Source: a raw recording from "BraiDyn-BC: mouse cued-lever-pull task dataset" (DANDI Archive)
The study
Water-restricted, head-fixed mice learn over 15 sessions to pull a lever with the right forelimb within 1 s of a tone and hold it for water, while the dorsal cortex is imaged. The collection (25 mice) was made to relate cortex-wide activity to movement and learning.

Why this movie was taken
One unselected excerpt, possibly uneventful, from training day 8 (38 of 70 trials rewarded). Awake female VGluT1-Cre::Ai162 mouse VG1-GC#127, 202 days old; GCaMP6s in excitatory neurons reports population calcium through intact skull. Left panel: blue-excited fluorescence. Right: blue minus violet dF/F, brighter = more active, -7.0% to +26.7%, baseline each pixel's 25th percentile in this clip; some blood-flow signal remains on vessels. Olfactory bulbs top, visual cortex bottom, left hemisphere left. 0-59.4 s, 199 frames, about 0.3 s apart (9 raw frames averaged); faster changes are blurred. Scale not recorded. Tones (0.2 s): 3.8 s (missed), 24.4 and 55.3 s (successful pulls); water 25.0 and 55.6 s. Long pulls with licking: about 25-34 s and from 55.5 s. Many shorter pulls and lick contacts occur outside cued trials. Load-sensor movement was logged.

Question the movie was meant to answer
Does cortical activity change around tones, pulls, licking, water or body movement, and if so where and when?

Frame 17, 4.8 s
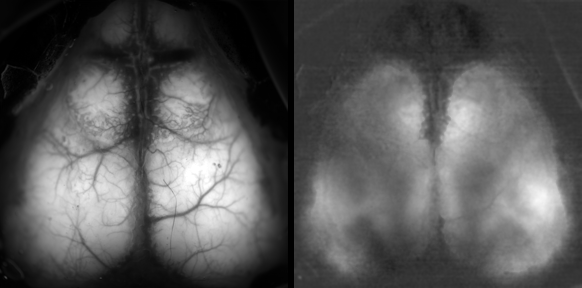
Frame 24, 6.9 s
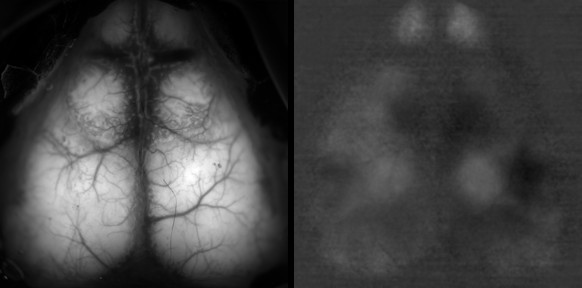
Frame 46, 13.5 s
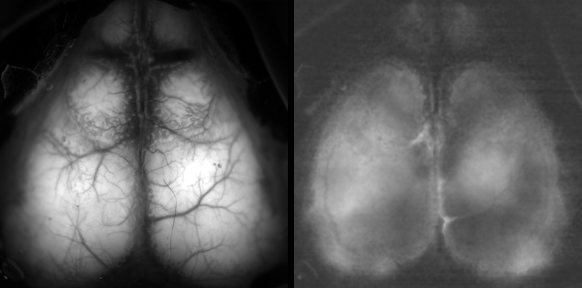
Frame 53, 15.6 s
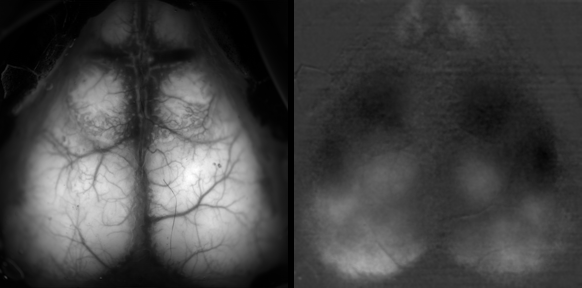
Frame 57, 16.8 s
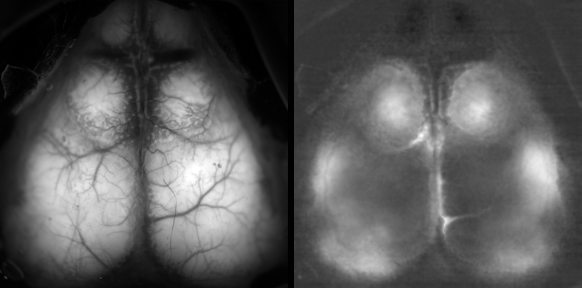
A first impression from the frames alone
The two burst foci seem to shift together: the more posterior the lateral focus, the closer to the midline the frontal focus. Seen: the notes treat the four bursts as one repeated pattern, but the foci are not in the same place. The right lateral focus is most anterior at 16.8 s, similar and intermediate at 20.1 and 49.8 s, and most posterior at 4.8 s. Judged by eye, the frontal focus lies farthest from the midline at 16.8 s, then 49.8, 20.1 and finally 4.8 s. Retrosplenial strips are clearly active at 4.8 s but not at 16.8 s. Known: posterior sensory areas and retrosplenial cortex connect preferentially with medial secondary motor cortex, and barrel cortex with whisker motor cortex. Inference: the bursts may be different points on a topographic sensory-to-frontal map, for example whisker-like at 16.8 s and more auditory, visual-association or posterior-whisker-like at 4.8 s (after the tone), rather than one fixed event. Four bursts, and clipping at 49.8 s, make this tentative.

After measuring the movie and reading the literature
Side and frontal brain hotspots shift together
In four brief bursts of mouse cortical activity, the further back the hotspot on the side of the brain, the nearer the midline its frontal partner lay, a trend also seen in most other recordings checked and resembling a known touch-to-motor wiring map.

First what is missing. Atlas registration, face and whisker video and the full sessions could not be used, so area names, causes and any role of the missed tone at 4.8 s are untested. One test also came out against the claim: among other strong events, which are the fairest comparison, the right hemisphere shows no relation (rho -0.11, p 0.34, N=22; left -0.49, p 0.016).

What is seen: in 4 of 4 bursts the two hotspots shift together. From 16.8 to 49.8, 20.1 and 4.8 s the right lateral focus moves back (168, 181, 184, 198 px) while the frontal focus nears the midline (42, 35, 30, 25 px), and the left hemisphere keeps the order. The nearly unclipped, uncorrected panel agrees on the right, and motion is negligible.

Does it repeat? Without the bursts, 10 of 12 movie-hemispheres have the same sign, pooled rho -0.49 right and -0.67 left, robust to leaving out any movie. Few are significant alone. The one movie without licks goes the other way, not significantly. Posterior events alone keep the relation on the left but not on the right, unless the preceding frame is subtracted (-0.61, N=14). Seed maps, which need no event picking, step medially in 20 of 20 half-movie-hemispheres of five movies, though posterior correlations are weak in 7 of them, including all 4 of the main movie's. Against a circular-shift null the slopes give p 0.03-0.19 per movie. Movies are six, mice four, and hemispheres are not independent.

Could the processing make it? Averaging nine raw frames hides motion within a burst: foci do move in the frame after the 16.8 s peak, and subtraction moves the 49.8 s foci. So phase sampling may contribute and needs 30 Hz data. The 25th-percentile baseline and clipping do not easily produce a matched shift. Vessel residue spoils some left foci. The clip is one unselected minute, so frequency in the session is unknown.

The best explanation is known anatomy: somatosensory cortex maps onto frontal cortex in reflected order (PMC11469677), with caudal parietal cortex projecting more medially in rat (PMC3556600); spontaneous barrel-motor coupling is established (PMC5328594). Whether bursts slide along a map or blend a few modules is unresolved. The dataset paper, in the passages read, does not report the relation.

Verdict: the observation holds for these bursts and the trend recurs in most movies. The mechanism is inferred, and it is a further example of a known topography.

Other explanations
1. A few fixed modules (orofacial, whisker, posterior-medial) blended, rather than a continuous map. About 45% as the finer description; compatible with the explanation above. For: intermediate seeds have no distinct intermediate frontal partner once the end seeds are removed; the ordinary-frame right relation depends on anterior events. Against: single compact foci, stepwise shifts in both halves of the movies. Not settled.

2. A moving sequence within each burst, sampled at different phases by 0.3 s averaging. About 15%. For: the fading 16.8 s burst shifts to about 160/48 px in frame 58; subtraction moves 49.8 s. Against: 4.8 s stays posterior-medial for two frames, and the pooled relation also holds in next frames (right -0.78, left -0.45). Needs the 30 Hz raw data.

3. Clipping, motion or haemodynamic correction as sole cause. Under 5%: checks.

4. Vessel residue. Distorts several left frontal foci and frame-after-peak foci; does not explain the right peak-frame foci.

5. Chance in the four bursts. About 10%, given that the strong-event subset on the right does not repeat the relation.

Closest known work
Nearest: PMC11469677 (opened by passages; eLife 2024). Axon tracing and optogenetics with wide-field imaging show a mirror-reflected map of whisker somatosensory cortex in motor cortex, reflected along an anterolateral-posteromedial axis. Same: ordered sensory-frontal pairing. Differs: evoked, and quantified as sensory ML against frontal AP; here spontaneous or self-generated, sensory AP against frontal ML.

PMC3556600 (opened by passages): in rat, SI and SII project to the AGm-AGl border, the more caudal posterior parietal cortex more medially. Same direction; anatomy only.

PMC5328594 (opened by passages): spike-triggered and spontaneous GCaMP maps link barrel and motor cortex bilaterally, attributed to known axonal connections.

PMC3928052 and PMC6608481: tried, not in the open collection; not read.

Left as new: only that the position varies from burst to burst within one minute of task behaviour, along these two axes.

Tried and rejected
- Saturation, motion and correction as sole cause.
- Partial-correlation test of continuous map against modules: inconclusive, peaks broad and medial; negative everywhere in rec_16130820 right.
- Retrosplenial link: rises toward posterior seeds in rec_16130820, rec_16130804 and rec_16130770, flat in the main movie, weak in rec_16130827. Unsupported as a general claim.
- Robustness grid of 4 measures x 3 thresholds: all-event rho negative in 24 of 24 hemisphere results, but right not significant for strong peak events and for all three lagged-frontal settings.
- Event sets with the bursts included (main right -0.65, left -0.96) were not used as evidence.

